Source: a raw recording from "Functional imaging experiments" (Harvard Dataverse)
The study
Two-photon imaging of one mushroom body output neuron type per fly (MBON03, MBON04 or MBON22) in 27 tethered Drosophila, each recorded in five 5-min trials labelled alone, before, during, after-1h and after-2h. Housing and presentation of a second, freely moving fly differ between groups.

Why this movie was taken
It is epoch 3 of 5 (file label "during"), about 14 min after epoch 1 began, from a single-housed adult female never given a second fly (inferred from "iso-alone"). Epoch 1 is this fly's control. The fly is head-fixed on an air-supported ball; walking is not shown and there is no timed stimulus. MBON03 (MBON-beta'2mp) neurites express GCaMP6s and tdTomato. Three panels show one field: top, green, GCaMP6s (calcium); middle, GCaMP6s dF/F, black (0 or less) to pale yellow (2 or more), F0 being each pixel's 20th percentile in this movie, with dim pixels damped; bottom, magenta, calcium-insensitive tdTomato. Single plane, 0.311 µm/pixel, orientation unknown; 300 frames, 1.00 s apart, each the mean of 8 raw frames. Aligned on tdTomato and smoothed; exposed edges filled by reflection. Focal drift, deformation and bleaching are uncorrected, so changes shared with tdTomato may not be calcium. The authors excluded the first minute because the onset of laser scanning appeared to affect fluorescence.

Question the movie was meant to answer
Does calcium in MBON03 neurites change over time in a fly that stays alone, and if so, where and when, and is the change shared with tdTomato?

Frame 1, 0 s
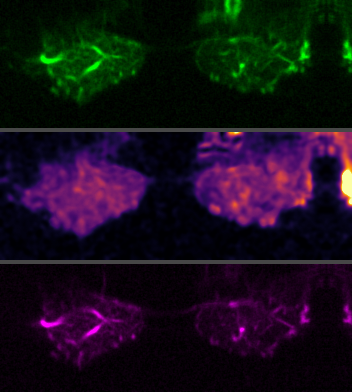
MBON03 is a glutamatergic mushroom body output neuron with one cell per hemisphere, whose dendrites fill the β'2mp zone of the opposite mushroom body (PMC4273437). The two leaf-shaped arbors filmed here are therefore probably the dendritic fields of two sister cells, and the faint process between them, seen best with tdTomato, probably carries neurites crossing the midline. From other work, Kenyon cells excite such neurons with acetylcholine, dopamine neurons adjust those synapses, and activating the M4/M6 group that includes MBON03 makes flies avoid (PMC4416108). Calcium enters as the neuron depolarises, and GCaMP6s reports it with a decay of about a second or more, so individual spikes blur together. With no companion and no timed stimulus, this recording probes ongoing activity and how stable it is.

The thick branches and fine twigs are bright in both GCaMP6s and tdTomato, which mostly reflects neurite volume and expression. Dividing by baseline removes that pattern: both arbors start moderately above their own low level, fairly evenly in one and more patchily in the other, with small hot spots at its margin. That could be network drive shared across hemispheres, but the start of laser scanning, focus or later bleaching could also produce it, and one frame cannot show whether tdTomato shares it. The saturated patch beyond the dark gap lies in mirrored edge fill, so it is not evidence of activity.

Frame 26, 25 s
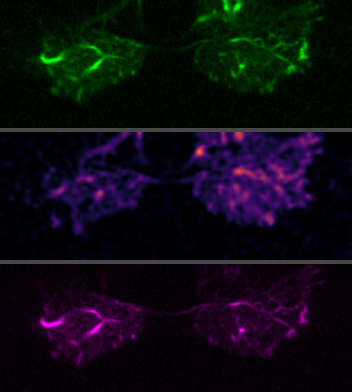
Calcium in both MBON03 arbors probably jumps within a second of scan onset and then falls, with one clear rebound on the way. Twig GCaMP6s peaks at about 1 s. The arbor with the thick forked trunk declines from there, while its partner stays near its peak until about 5 s and is still the higher at 25 s. By 16 s the trunk arbor has lost about two thirds of its excess, then both rise again at 17–19 s, roughly doubling the trunk arbor's excess, before falling once more.

A rebound fits a new burst of input better than simple clearance of one burst, and a fall this slow outlasts GCaMP6s decay, so synaptic drive or excitability is probably waning unevenly. TdTomato in the twigs also falls, by about a tenth to a seventh, so bleaching contributes, but the GCaMP6s loss is about three times larger. All of this lies within the excluded first minute, so the fly's response to laser onset, or a light effect on GCaMP6s itself, could produce it.

Some of the pattern is focal: the midline process and the partner's upper branches sharpen in tdTomato too, and the remaining dF/F at 25 s partly traces them. The lasting difference between sides is therefore weak evidence for unequal activity.

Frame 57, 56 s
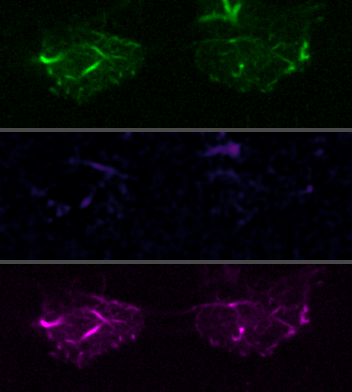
Calcium in both MBON03 arbors probably keeps falling until it nears its low level for this recording. The fall is uneven: after a low at 25–26 s the trunk arbor rebounds at 27–30 s, its twig dF/F going from about 0.2 to 0.3, and its partner makes a smaller rise, before both decline together. The trunk arbor is almost flat by 51 s, while the partner keeps a weak, diffuse signal that is nearly gone at 56 s.

Twig GCaMP6s loses far more than tdTomato, which drops by about a tenth in the partner and less in the trunk arbor, so lost calcium or dimming of GCaMP6s itself fits better than focus alone, with some bleaching added. Waning Kenyon cell drive or falling excitability could cause it, but all of this lies in the excluded first minute. Near-zero dF/F does not mean silence, only closeness to F0.

Focus still shapes the details: the branch pattern in tdTomato changes between 25 s and 28 s, just as the rebound begins, and the last dF/F streaks partly trace the shifted fork. That rebound and the partner's later decline may be partly focal.

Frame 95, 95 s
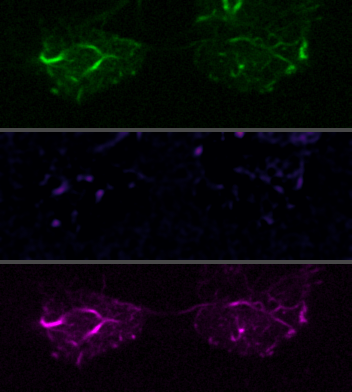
Calcium in both MBON03 arbors settles at its low level, with no sustained or strong rise after the excluded first minute. A faint, diffuse dF/F signal of under 0.1 lingers in both arbors at 57–60 s, lasts slightly longer in the thick-trunked one, and is gone by 65 s, so it looks like the tail of the early fall. Kenyon cell drive is probably low or steady here, so synaptic input and calcium removal roughly balance. GCaMP6s would blur steady firing into a constant level, so this does not show silence.

The streaks and spots that come and go for 1–5 s, most clearly around 72 s and 82–85 s, follow thick neurites. By 95 s the fork has changed shape and the midline process and the partner's upper branches are sharper in tdTomato as well as GCaMP6s, so the plane has probably shifted or the tissue deformed.

This plateau makes the earlier fall look like a transient that ended, consistent with an effect of laser onset, though dF/F shown as black cannot reveal a further decline below F0.

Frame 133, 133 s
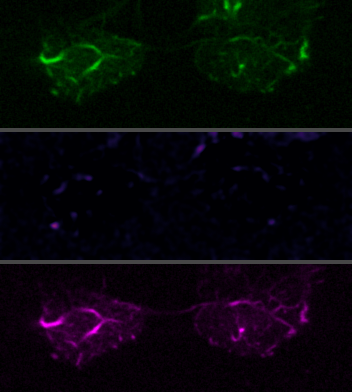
Both MBON03 arbors hold calcium near its recording low, with no sustained or arbor-wide event. Kenyon cell drive, inhibition and neuromodulation are probably close to steady in this solitary fly, extending the plateau that followed the early transient by almost 40 s. Ongoing firing could still be hidden in a constant GCaMP6s level. Twig GCaMP6s even sinks slightly below F0, but tdTomato fades too, so bleaching explains part of that drift.

The fine twigs, where most Kenyon cell synapses probably lie, stay almost flat in dF/F. Weak spots appear for 1–3 s at a time, near 103 s, 112–114 s and 123 s, and most strongly at 130–132 s, with dark gaps between. They sit along thick neurites and at recurring points on the margins instead of filling a dendritic field. This fits small tissue movements, perhaps as the fly walks or moves its proboscis, better than synaptic input. TdTomato keeps nearly the same branch pattern, so any displacement is slight, and brief local calcium entry cannot be fully excluded.

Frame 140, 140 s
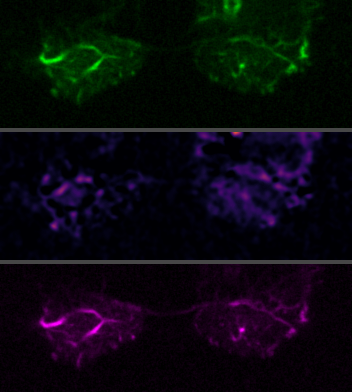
Calcium probably rises in both MBON03 arbors, the first multi-second departure from the plateau. After near-zero dF/F at 134 s, the partner arbor starts at 135 s and the thick-trunked arbor follows by 137 s. The partner dips at 138 s, then by 140 s its signal spreads through the fine twigs, while the trunk arbor stays patchier and weaker.

Involvement of the twigs, where Kenyon cell input probably lands, fits a modest increase in synaptic drive, perhaps shared between hemispheres or linked to the fly moving. Twig GCaMP6s in the partner gains more than half over its low level by 140 s, whereas tdTomato there gains only a few per cent, so a plain gain in focused neurite is a poor explanation.

Movement still contributes: at 139–140 s the fork and the midline process change in tdTomato and fine twigs blur in both markers, which can spread light into dim gaps and inflate dF/F. Spots also recur along thick branches and margins. The side difference and the short lead are therefore uncertain, and whether the rise lasts is still open.

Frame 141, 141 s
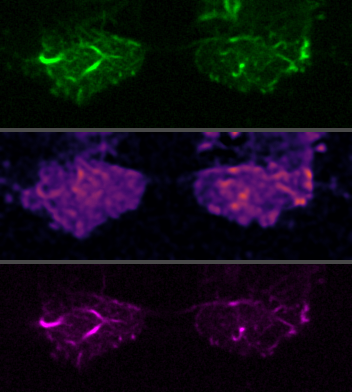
Calcium jumps across both MBON03 arbors within about one second, the clearest event since the plateau began and too late to be a laser-onset response. The thick-trunked arbor goes from scattered dF/F spots to a nearly complete fill, fine twigs included. Its partner, already raised, becomes stronger and more uniform, so the lag at 140 s has closed.

A fill this broad in both fields fits a burst of firing that opens calcium channels throughout the dendrites, probably driven by Kenyon cell input shared between hemispheres or a change in the fly's arousal or movement. One-second sampling cannot show where it starts.

Twig GCaMP6s rises by roughly half in one second while tdTomato there gains only about 5%, so calcium is the best explanation. The plane did shift: the fork changes shape and the midline process fades in tdTomato. That could exaggerate hot spots along branches and the partner's outer margin, and suggests the fly may have moved. The weak 140 s signal now looks more like the start of a real rise, though blur contributed.

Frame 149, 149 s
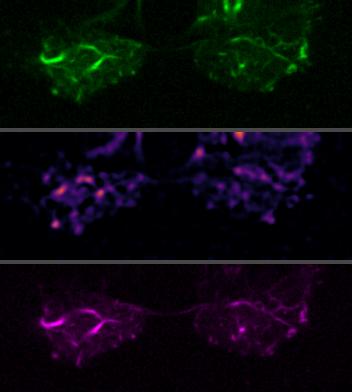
Calcium peaks in both MBON03 arbors at about 142–143 s and then drains from both almost together, bringing a bilateral rise of roughly 14 s to a low. Diffuse dF/F in the fine twigs falls steadily, losing half its height in about 3 s, and only about a quarter to a third is left by 148–149 s. Pumps and exchangers probably clear calcium as the burst stops. The fall is somewhat slower than GCaMP6s decay after a short burst, so firing may taper instead of ending abruptly. The matched timing supports drive or a change of state shared between hemispheres, though the cause remains unseen.

The twigs lose far more GCaMP6s than tdTomato, which slips by about a tenth at most, and this favours real calcium loss. By 149 s, however, the midline process and the partner's upper branches sharpen in tdTomato as well, and the leftover dF/F breaks into spots and streaks along neurites. Those remnants are probably largely tissue shift, and the return of focus means movement may have accompanied the event.

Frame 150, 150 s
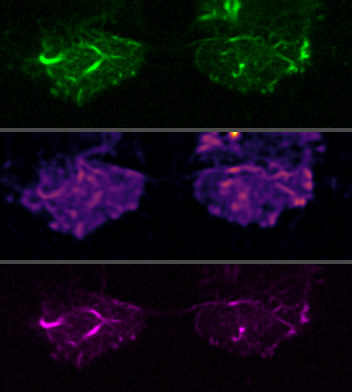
Calcium rises again across both MBON03 arbors within about a second, so the low at 149 s was a brief lull. Scattered dF/F spots give way to a moderate, nearly complete fill of both dendritic fields, fine twigs included, with no visible lead on either side. A renewed burst of firing probably reopens calcium channels throughout the dendrites, driven by shared Kenyon cell input or a change in arousal or movement that comes in bouts.

Twig GCaMP6s rises by about a quarter to a third in a second while tdTomato there gains only about 5%, which favours calcium over a gain in focused neurite. Yet the plane shifts again, as at 141 s: the midline process fades and the partner's upper branch breaks up in tdTomato. The strongest dF/F along that branch and the outer margin is therefore less trustworthy than the diffuse fill. The repeated pairing hints that the fly moves as MBON03 activates, but leaves some focal contribution possible.

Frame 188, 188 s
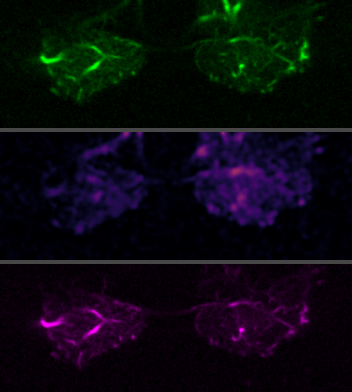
Calcium in MBON03 now rises and falls in repeated bouts, so the steady plateau seen before 135 s has given way to intermittent activity. The 150 s rise peaks at 151–152 s and is gone from much of both arbors by 158 s. Moderate fills follow at 161–163 s and again at 170–172 s, both arbors are low at 175 s, and a stronger fill peaks at 181–183 s and has mostly drained from the thick-trunked arbor by 188 s. Both dendritic fields, fine twigs included, take part each time, which suggests bursts of Kenyon cell input or arousal changes shared between hemispheres. In other flies, activity across the whole brain rises with each spontaneous walking bout (PMC10168698), so walking is a plausible trigger. The bouts come roughly every 8–11 s, but four are too few to establish a rhythm.

Twig tdTomato swings by under a tenth, far less than GCaMP6s, favouring calcium. At 182 s the plane shifts again, but at 163 s the midline process and branches stay much as in the quiet frames, which weakens the idea that every rise accompanies a shift.

The partner keeps more signal at 188 s because its calcium rises a second time at 185–186 s while the trunk arbor keeps falling, so the sides can differ within a bout.

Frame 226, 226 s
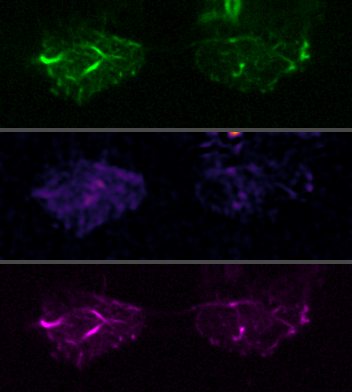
Calcium in MBON03 makes two more bilateral excursions, then the two arbors part company. After a low at about 192 s both fill moderately at 195–199 s, sink by 204 s, and rise again from 207 s to a stronger peak at 208–210 s, fine twigs included. Shared Kenyon cell input or a change in arousal probably drove these bouts. The thick-trunked arbor then rises again alone at 215 s while its partner keeps falling, and after a low in both at 220 s it refills at 221–225 s with its partner near its low, reversing the side difference at 186–188 s. At 226 s that fill is already weakening.

The two dendritic fields probably belong to different cells, so local input or inhibition could raise one alone, and shared drive is not the whole story. The midline process and neurites above the partner blur in tdTomato, and at 220–222 s the trunk arbor's half nearer the midline brightens in it, so an uneven tilt of the plane could contribute. At 223–225 s tdTomato is even across the trunk arbor and the fill persists, which favours a real difference.

The twigs' tdTomato changes far less than their GCaMP6s through the bouts, favouring calcium. The spots along thick branches and the partner's outer margin at 194 s and 220 s are probably tissue shift.

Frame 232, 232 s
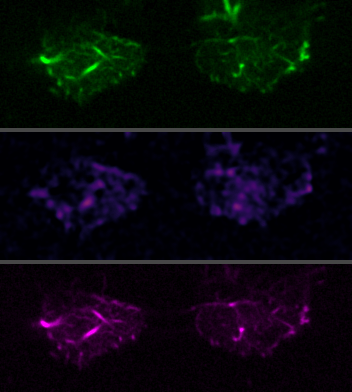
Calcium balance between the two MBON03 arbors shifts again: the thick-trunked arbor loses its even fill as its partner makes a modest rise. The trunk arbor fades from 226 s to a low at 228–229 s, when the partner is also near its own low. The partner's central twigs begin to rise at 229 s, strengthen at 230 s, and hold a modest signal to 232 s, level with the trunk arbor.

Unequal local input or inhibition could let each side rise at its own time. However, at 230 s the neurites above the partner change shape and the trunk arbor's outer half becomes dark and gapped while its half nearer the midline stays lit and brightens in tdTomato too, which looks like an uneven shift of the plane. TdTomato in the partner's twigs gains only a few per cent while GCaMP6s gains about a quarter, so some calcium rise there is likely, but the spots along its upper branch and outer margin are less trustworthy. This handover is weaker evidence than the earlier bilateral bouts.

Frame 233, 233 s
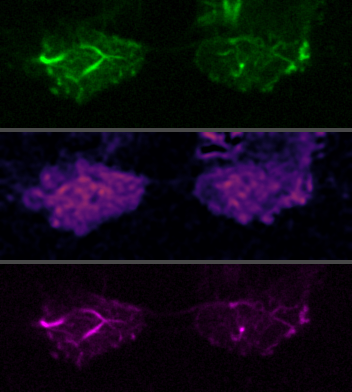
Calcium surges in both MBON03 arbors within about one second, bringing the two sides back into step after the uneven handover. The thick-trunked arbor goes from scattered dF/F spots to a nearly complete fill, and its partner builds on its modest rise, fine twigs included. A new burst of firing, probably from shared Kenyon cell input or a change in arousal or movement, would depolarise both dendritic fields together. Whatever made the sides differ at 226–232 s therefore did not stop them from being recruited jointly.

GCaMP6s between the thick branches rises by roughly a half while tdTomato there gains only about 5–7%, favouring calcium. The plane shifts too: in tdTomato the fork becomes continuous and the midline process clearer, unlike its fading at 141 s and 150 s, so these rises do not share one focal change. Blur still inflates some dF/F, notably the ring around the trunk's bright end and the haze above the partner, which is faintly present in tdTomato.

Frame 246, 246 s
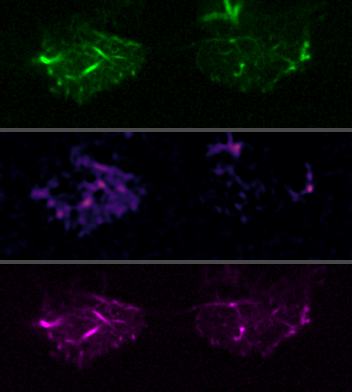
Calcium in both MBON03 arbors builds to a strong bilateral peak at 234–235 s, then drains over about 7–9 s, sooner and more completely in the partner. Its twigs have dimmed by 239 s and are almost flat by 242–244 s. Half the rise takes 4–5 s to clear, probably slower than GCaMP6s decay alone, so firing may taper rather than stop abruptly.

The thick-trunked arbor weakens by 242 s but refills modestly and diffusely at 243–245 s while its partner stays low, then turns patchy by 246 s. A similar one-sided fill at 221–225 s followed the bout that peaked at 208–210 s, which modestly strengthens the case for local input or excitability acting alongside shared drive.

Twig GCaMP6s more than doubles at the peak, while tdTomato gains about 11–15% and returns as the bout ends. That small shared part may be slight focus change or GCaMP6s light leaking into the tdTomato channel, and is too small to explain the main bout. The fork shifts and breaks up at 234 s, and neurites above it sharpen in both markers, so the trunk's hot spots are partly focal, as are probably the partner's persistent outer-margin spots.

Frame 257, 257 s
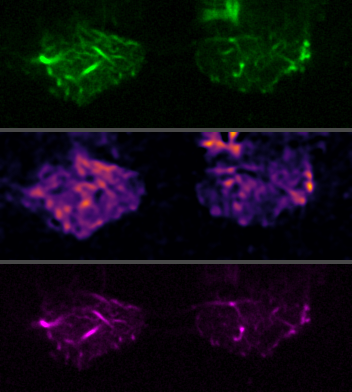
Calcium in both MBON03 arbors falls to a short quiet phase and then surges again, so the intermittent bouts continue late into the recording. The thick-trunked arbor loses its one-sided fill by 250 s, and both sides stay near their lows until 253 s. A very faint diffuse signal at 254–255 s, slightly clearer in the partner, becomes a broad fill of both dendritic fields by 257 s, fine twigs included and stronger in the trunk arbor. Shared Kenyon cell input or a change in arousal or movement probably triggers a new burst, with local excitability perhaps setting its size on each side.

Twig GCaMP6s rises by about 40–70% while tdTomato there gains about a tenth. The fork and main branches look almost the same in tdTomato at 257 s as at 246–249 s, when dF/F was much lower, which favours real calcium entry. The plane does move during the rise itself, however, since the fork forms a joined V at 255 s and is broken at 257 s. The neurites above the partner blur and double in GCaMP6s, so their high dF/F is less trustworthy, as are the outer-margin spots.

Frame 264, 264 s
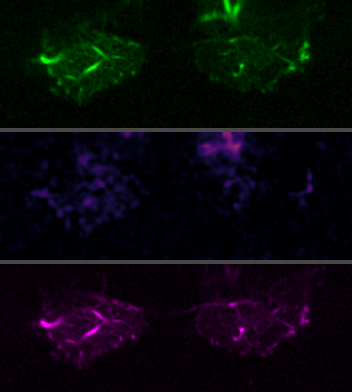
Calcium in both MBON03 arbors holds for about 3 s and then drains by 264 s, completing another bilateral bout of roughly 7–9 s. The thick-trunked arbor starts down first, slipping after 257 s, while its partner climbs slightly to 260 s. Both then drop fast at 261–262 s. By 264 s the partner's twigs are almost flat, but the trunk arbor retains a faint, patchy signal. Shared drive probably waned as pumps and exchangers cleared calcium, with local input or excitability shaping each side's decline.

TdTomato in the twigs falls by under a tenth from 260 s to 264 s while GCaMP6s loses about 30–40%, which favours real calcium loss. The midline process and the partner's upper branch sharpen again in tdTomato, so a modest shift accompanies the decline. The signal left above the partner and at its outer margin is probably largely focal.

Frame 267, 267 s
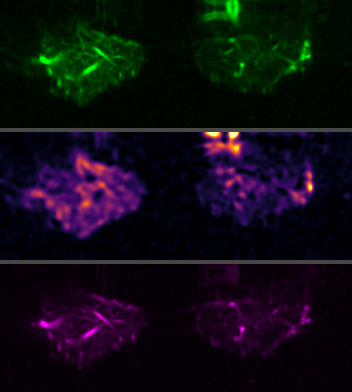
Calcium surges again in both MBON03 arbors only a few seconds after the last bout drained, much more strongly in the thick-trunked arbor. A faint, diffuse dF/F haze spreads through that arbor at 265 s, barely present in its partner. Both then jump by 266 s and hold or climb slightly at 267 s: the trunk arbor fills almost completely, twigs included, while its partner's fill is weaker and patchier. Shared Kenyon cell input or a change in arousal probably starts the burst, with local input or excitability setting its size on each side, as at 257 s.

Twig GCaMP6s rises by about 40–50% from 265 s while tdTomato gains about a tenth, favouring calcium, though some focal gain is possible. The plane shifts at 266 s: the fork changes shape, leaving dark gaps in dF/F, and the midline process fades. The haze at 265 s precedes this visible shift, hinting that calcium began first, though it is weak. Hot spots along branches, above the partner and at its outer margin remain less trustworthy.

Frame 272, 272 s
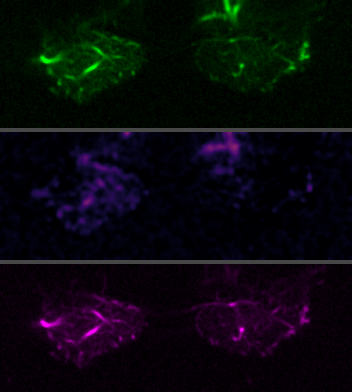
Calcium peaks at about 268 s in the thick-trunked MBON03 arbor and a second earlier in its partner, then drains from both, ending a bilateral bout of roughly 7 s. The partner loses about half of its diffuse dF/F by 269 s and is nearly flat by 270–271 s, while the trunk arbor fades over about 4 s and keeps a faint, patchy signal at 272 s. Each side loses half its height in about 2 s, and the partner rose less, so it simply reaches its low sooner. This lag need not mean slower calcium clearance or prolonged firing in the trunk arbor. Falling Kenyon cell drive followed by pumping and GCaMP6s decay could account for most of the decline.

Twig tdTomato falls by about a tenth through the decline, far less than GCaMP6s, so lost focus alone is a poor explanation and real calcium loss is likely. The plane still shifts: the midline process becomes a little clearer and the fork moves back toward a V. The trunk arbor's outer half darkens before the half nearer the midline, much as at 230 s, and tdTomato shows the same slope, so that gradient may be tilt rather than local calcium handling.

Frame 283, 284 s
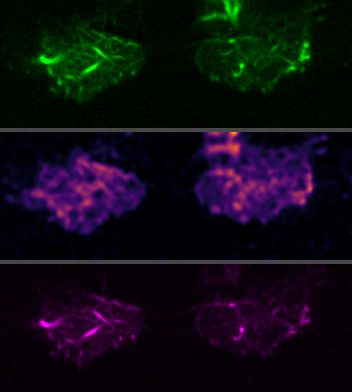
Calcium in both MBON03 arbors drains to a brief low and then rises in another bilateral bout, which starts together on both sides and fills the partner first. The thick-trunked arbor loses its faint leftover fill, and by 277 s both sides hold only weak spots. One second later both dendritic fields are lit but patchy. The partner climbs on to a broad fill by 281 s while the trunk arbor holds a weaker level, then by 284 s the trunk arbor fills too and the partner is slightly higher still. Shared Kenyon cell input or a change in arousal probably starts the burst, and sustained or repeated firing would explain why calcium persists and steps up over 6 s. The trunk arbor was stronger at 257 s and 267 s, so local input or excitability may tip the balance from bout to bout.

The fork and the partner's main branches keep nearly the same shape in tdTomato from 277 s to 281 s and 284 s. At 281 s the partner's GCaMP6s is about 90% higher than at 277 s, against a tdTomato gain of under a tenth, making this strong evidence for calcium entry. The outer-margin and upper-edge hot spots, which also persist at the low, remain less trustworthy.

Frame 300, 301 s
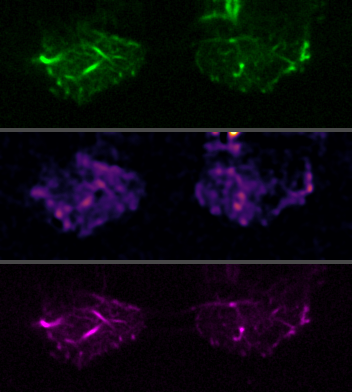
Calcium in both MBON03 arbors peaks at 285 s, drains and surges once more, so the recording ends with activity still coming and going. By 289 s the thick-trunked arbor is reduced to scattered spots and its partner to a faint signal. A weak haze at 292 s becomes a strong fill within about a second, twigs included and larger in the trunk arbor, and peaks at 293–294 s. It then fades, with a small second rise near 299 s, and does not fully clear by 301 s. Falling drive and calcium removal probably shape this decline, and the late bump suggests that firing had not stopped. The trunk arbor is stronger at 285 s and 294 s although the partner filled first at 281 s, consistent with shared drive modified by local input or excitability.

The branch pattern in tdTomato stays nearly the same at 284 s and 301 s. Twig tdTomato gains about 8–11% at the new peak, against 45–75% for GCaMP6s, favouring calcium. The recurring streaks and dark hole near the fork probably reflect displacement from the F0 plane.

Overall, this solitary fly's MBON03 moves from an early transient and plateau to repeated bilateral bouts after about 135 s. Their trigger remains unseen, but no companion is needed.

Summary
MBON03 probably integrates acetylcholine input from Kenyon cells, adjusted by dopamine, and sends glutamatergic output that biases behaviour toward avoidance (PMC4416108). There is one such cell per hemisphere, with dendrites in the opposite β'2mp zone (PMC4273437), so the two filmed arbors are probably the dendrites of two sister cells. Both start with raised GCaMP6s, peak at about 1 s, rebound near 18 s and 28–30 s, and reach their recording low by about 65 s, mostly within the excluded first minute. They stay low, with only weak, patchy departures, until 134 s. Calcium then rises from 135 s, jumps across both arbors at 141 s and peaks near 142 s. Bilateral rises recur with peaks near 151, 162, 171, 182, 196, 209, 234, 257, 267, 285 and 294 s, and a partial signal remains at 301 s. Most rise within one to a few seconds and lose half their height in about 2–5 s. This fits bursts of shared synaptic drive, followed by calcium removal and GCaMP6s decay. After the first minute the two arbors are strongly correlated (about 0.9), but bout size and decline differ, so local input or excitability may also act.

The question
Yes, in large part. Calcium in MBON03 very probably changes in this solitary fly: an early fall, a plateau at about 65–134 s, then repeated bouts across both dendritic fields, fine twigs included. The change is partly shared with tdTomato. TdTomato fades by about a fifth over the first minute, and its twig signal rises by about 5–15% in most bouts, while GCaMP6s rises by about 30–120% above its low. That shared part may be slight focus change or GCaMP6s light leaking into the tdTomato channel, and is too small to explain the bouts. The best evidence comes from moments with nearly the same branch pattern but very different GCaMP6s, such as 135 and 143 s, 235 and 246 s, and 277 and 284 s. Branch streaks, the partner's outer margin and the signal above it are partly focal. The early fall may reflect laser onset and bleaching: a similar fall opens all five recordings of this fly.

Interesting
1. The long quiet stretch, not the bouts, is what stands out. All five recordings of this fly show 12–17 bilateral bouts after the first minute, typically 11–16 s apart, without a companion. The calm at about 61–135 s is the longest, about 75 s against 38 s or less in the others. Intermittent activity therefore seems to be MBON03's usual state here, and the quiet could be a pause in walking, arousal or dopamine tone. I am confident of the pattern in this fly, not of the cause. Brain-wide activity rises with walking bouts in other flies (PMC10168698), so ball tracking with dopamine-neuron silencing in more solitary flies would test it.

2. The stronger arbor varies: the thick-trunked one at 221–225, 243–245, 257 and 267 s, the partner at 185–188 and 281 s. Because each field probably belongs to a different cell, local Kenyon cell input or inhibition could modify shared drive. My confidence is low to moderate, because tilt can mimic asymmetry. Fast volumetric imaging of both sides, with unilateral Kenyon cell silencing, would help.

3. The tissue moves in two ways. A slow change of the fork and midline process sets in after about 180 s and grows after 215 s. The first bouts come before it and share the plateau's branch pattern, so it did not start them. Brief shifts do tend to accompany bouts, though only moderately, as movement of the active fly would produce; they could also exaggerate dF/F. I am confident of the shifts, not of their cause. A calcium-insensitive green marker beside tdTomato in control flies, with volumetric imaging and behavioural video, would separate these.

